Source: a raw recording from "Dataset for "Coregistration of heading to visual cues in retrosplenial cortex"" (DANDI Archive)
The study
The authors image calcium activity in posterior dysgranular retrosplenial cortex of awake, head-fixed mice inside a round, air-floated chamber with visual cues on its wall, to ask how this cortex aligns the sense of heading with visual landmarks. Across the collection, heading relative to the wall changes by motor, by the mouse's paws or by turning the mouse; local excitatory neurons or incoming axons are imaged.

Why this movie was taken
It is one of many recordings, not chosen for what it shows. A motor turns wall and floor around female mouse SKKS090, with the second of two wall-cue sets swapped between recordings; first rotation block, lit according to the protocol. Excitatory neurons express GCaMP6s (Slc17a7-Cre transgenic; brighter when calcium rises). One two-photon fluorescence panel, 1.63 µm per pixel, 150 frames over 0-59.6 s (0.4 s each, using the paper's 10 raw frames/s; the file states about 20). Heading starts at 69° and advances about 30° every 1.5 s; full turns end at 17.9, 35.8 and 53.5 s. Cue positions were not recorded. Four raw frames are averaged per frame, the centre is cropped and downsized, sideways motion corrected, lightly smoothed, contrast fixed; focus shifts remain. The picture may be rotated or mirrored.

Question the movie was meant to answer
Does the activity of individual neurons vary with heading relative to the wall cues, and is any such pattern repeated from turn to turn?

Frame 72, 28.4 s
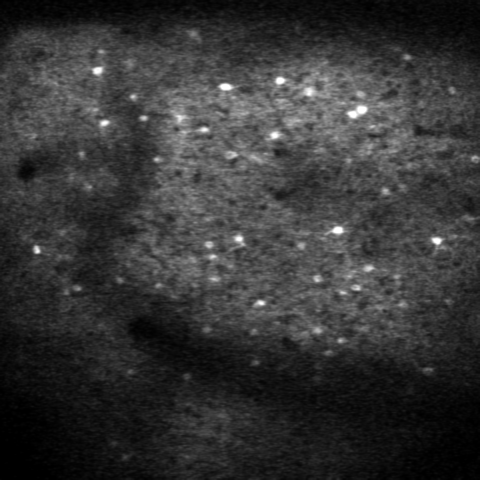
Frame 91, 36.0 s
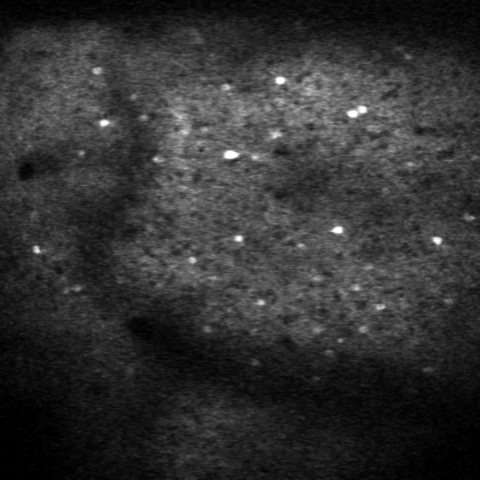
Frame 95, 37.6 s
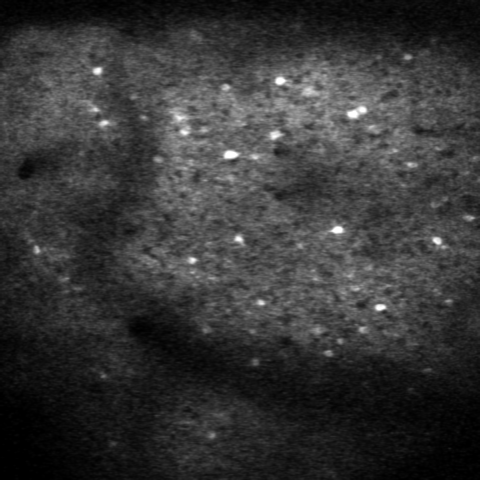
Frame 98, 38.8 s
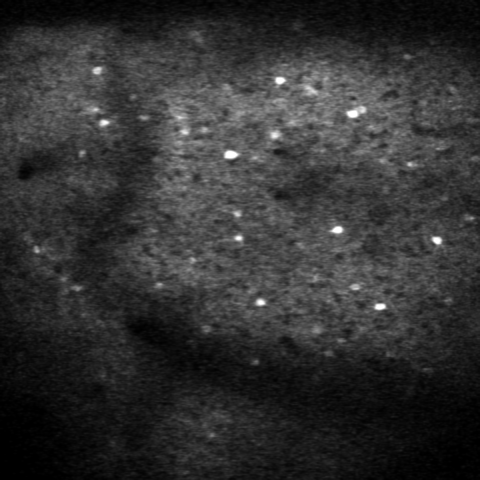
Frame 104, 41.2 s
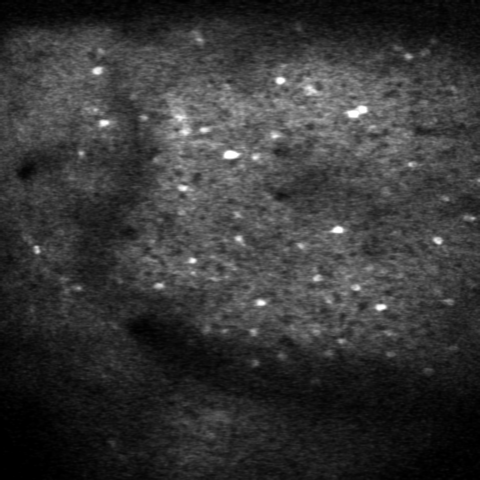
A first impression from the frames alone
Several neurons share one slow epoch of about 15 s, and a lower cell is off for most of it. Seen: the right-of-centre neuron and the upper-right pair turn on at about 27.6-28.4 s. The central neuron follows by 30.8 s. They stay bright for many seconds and mostly wind down at about 42-46 s. The lower-middle neuron, bright for most of the first 27 s, is weak or missing from about 32 to 40.8 s and strong again by 42.0-42.4 s. The notes treat these as separate cells. Inference: a slow network or behavioural state may hold one set on and release another, independently of the 17.9 s rotation. The opposition is not strict, because the central and lower-middle cells were both bright earlier. A slow focus change could also bring some cells in and take others out, although the dark somata look much the same.

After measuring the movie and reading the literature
Some brain cells share a slow active spell
In a mouse whose surroundings were slowly turned, 8 of 177 active cells in a navigation area stayed bright over roughly the same 15 seconds while another cell fell quiet, but the grouping is only slightly tighter than chance and its cause was not recorded.

In retrosplenial cortex, heading signals meet visual landmarks, and this movie was taken to see whether neurons follow heading as the room turns. The first reader saw something else: several cells on together for about 15 s, and one off for most of it. Tests that could settle its cause, against a z-stack, pupil or paw movement, cannot be run on this clip.

The cells do what was described. The right-of-centre neuron is on from 28.0 to 45.2 s, the upper-right pair from 27.6 to 46.0 and 28.0 to 42.4 s, and the central cell from 29.2 to 46.0 s, after an earlier long spell. The lower-middle cell fades over 27-36 s and snaps back at 41.6 s.

These are mainly calcium changes. At 27-28 s neither the static tissue pattern nor the dark somata change, and a focus proxy explains 10% or less of four of the five named cells, though 37% of the central one. The end is less clean: tissue pattern shifts at 42.4-44 s, after the lower-middle cell has turned on, and 98.7% of dark somata remain dark. Two cells vanish later, so focus may contribute to their loss. Four-frame averaging and smoothing cannot make 15 s plateaus; display clipping flattens their tops; the one-minute excerpt limits the test to one epoch and three turns.

Is it a network state? Only weakly, and not of the whole network. Eight of 177 cells share the epoch at the middle threshold, five and three at the others. Pairs of well-separated cells share both switch times beyond random placement at two thresholds (p=0.013, 0.025) and not at the strictest (p=0.47). An unguided scan picks this epoch each time, with p of 0.28, 0.01 and 0.09. Partners and opponents of the right-of-centre cell are no more numerous than for shifted traces. In other recordings the pair excess is clear in one of five at the middle threshold and in four at the looser one. The onset near 28 s is ordinary across the population; the largest changeover is at 41 s, with 29 onsets in 2 s. The lower-middle cell's silence is best treated as its own slow course.

Heading does not explain it: the epoch does not return a turn later. Movement or arousal is plausible but untested.

The passages read of the source paper analyse turn-averaged tuning and do not discuss such epochs. Slow co-activity with opposed cells, tied to arousal, is established in mouse prefrontal cortex. This is a modest instance of that known kind, in another area, about as likely chance overlap of slow plateaus as a shared state.

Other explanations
1. Independent slow plateaus, this set picked by eye: about 0.45. For: seed correlations at chance, best-window p 0.28 and 0.09 at two of three thresholds, nothing at threshold 0.6. Against: pair tests at 0.4 and 0.5.
2. Focus change: about 0.05 for the whole epoch; it may contribute to the end. For: static texture correlation with the earlier template falls 0.75 to 0.69 at 42.4-44.0 s, dark-soma contrast from -0.257 to -0.227; the focus proxy explains 0.37 of the central cell's variance (median of all cells 0.11); the central cell and (437,240) are not visible after 48 s (patches). Against: no step at 27-28 s; 98.7% of dark somata still dark afterwards; the lower-middle cell turns on at 41.6 s, before the fall; the proxy explains 0.01, 0.00, 0.10, 0.00 of the right-of-centre, upper-left, upper-right and lower-middle cells. The proxy can itself be altered by activity, and no z-stack exists.
3. Heading tuning: <0.05. One-turn-lag correlations -0.44, -0.32, -0.84, -0.26, 0.04; 1.7% of cells exceed 0.5. Three turns only.
4. Strict opposition of the lower-middle cell: <0.1. It fades gradually over 27-36 s, returns before the others end, correlates +0.16 with the central cell although -0.55 with two others.
5. A movement- or arousal-linked changeover at 41-42 s ending the epoch: about 0.4, untested. 29 onsets at 41.2 s and 25 offsets at 42.0 s per 2 s, limit 21.

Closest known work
Nearest: PMC6458908 (opened by passages), Okun 2019: mouse medial prefrontal spiking over tens of seconds is shared, about 30% of neurons oppose the population, and it follows pupil-linked arousal. Same: slow co-activity in awake cortex. Differs: spikes, area, pupil measured, long recordings. Left as new: only the place (dysgranular retrosplenial excitatory cells during forced rotation) and plateaus of about a turn's length; an opposed group is not shown here.
PMC10781645 (opened by passages): ultraslow sequences in medial entorhinal cortex; slow single-cell fluctuation but no oscillatory sequences in visual cortex or parasubiculum. Differs: area, darkness, periodicity.
PMC5766587 (opened by passages): anticorrelated ensembles at seconds scale in isolated somatosensory cortex. Differs: in vitro, layers.
PMC5557927 (opened by passages): retrosplenial cells firing in location-locked sequences during movement. Differs: position-tied.
PMC7318612 (opened by passages): axial shifts of several microns; somata change relatively little.
PMC11136495, PMC6124005, PMC8233040: abstracts in search results only.

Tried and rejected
Shared onset near 28 s as a population event: no (10 per 2 s; sustained onsets 4 per 2 s). Seed partners and opponents: no excess. A group ending at 25.6-28 s: p=0.037 at one threshold, 0.73 and 0.15 at the others, though sustained (>=8 s) offsets per 2 s peaked at 26.0 s with 11 against a limit of 9; not kept. Counts inside the reader's own window look strong (p 0.025, <0.001, 0.032) but the window was chosen after seeing the data, so they are not used. Turn-locked population repetition: -0.14 at one turn. Looser pair windows and 8 s or 12 s minimum lengths give mixed results (p from <0.001 to 0.52). Positive control: the onset detector finds whole-field events in 649 (33 per 2 s, limit 21). Sorting by centre of time makes a diagonal from any slow traces and is not evidence of a sequence.

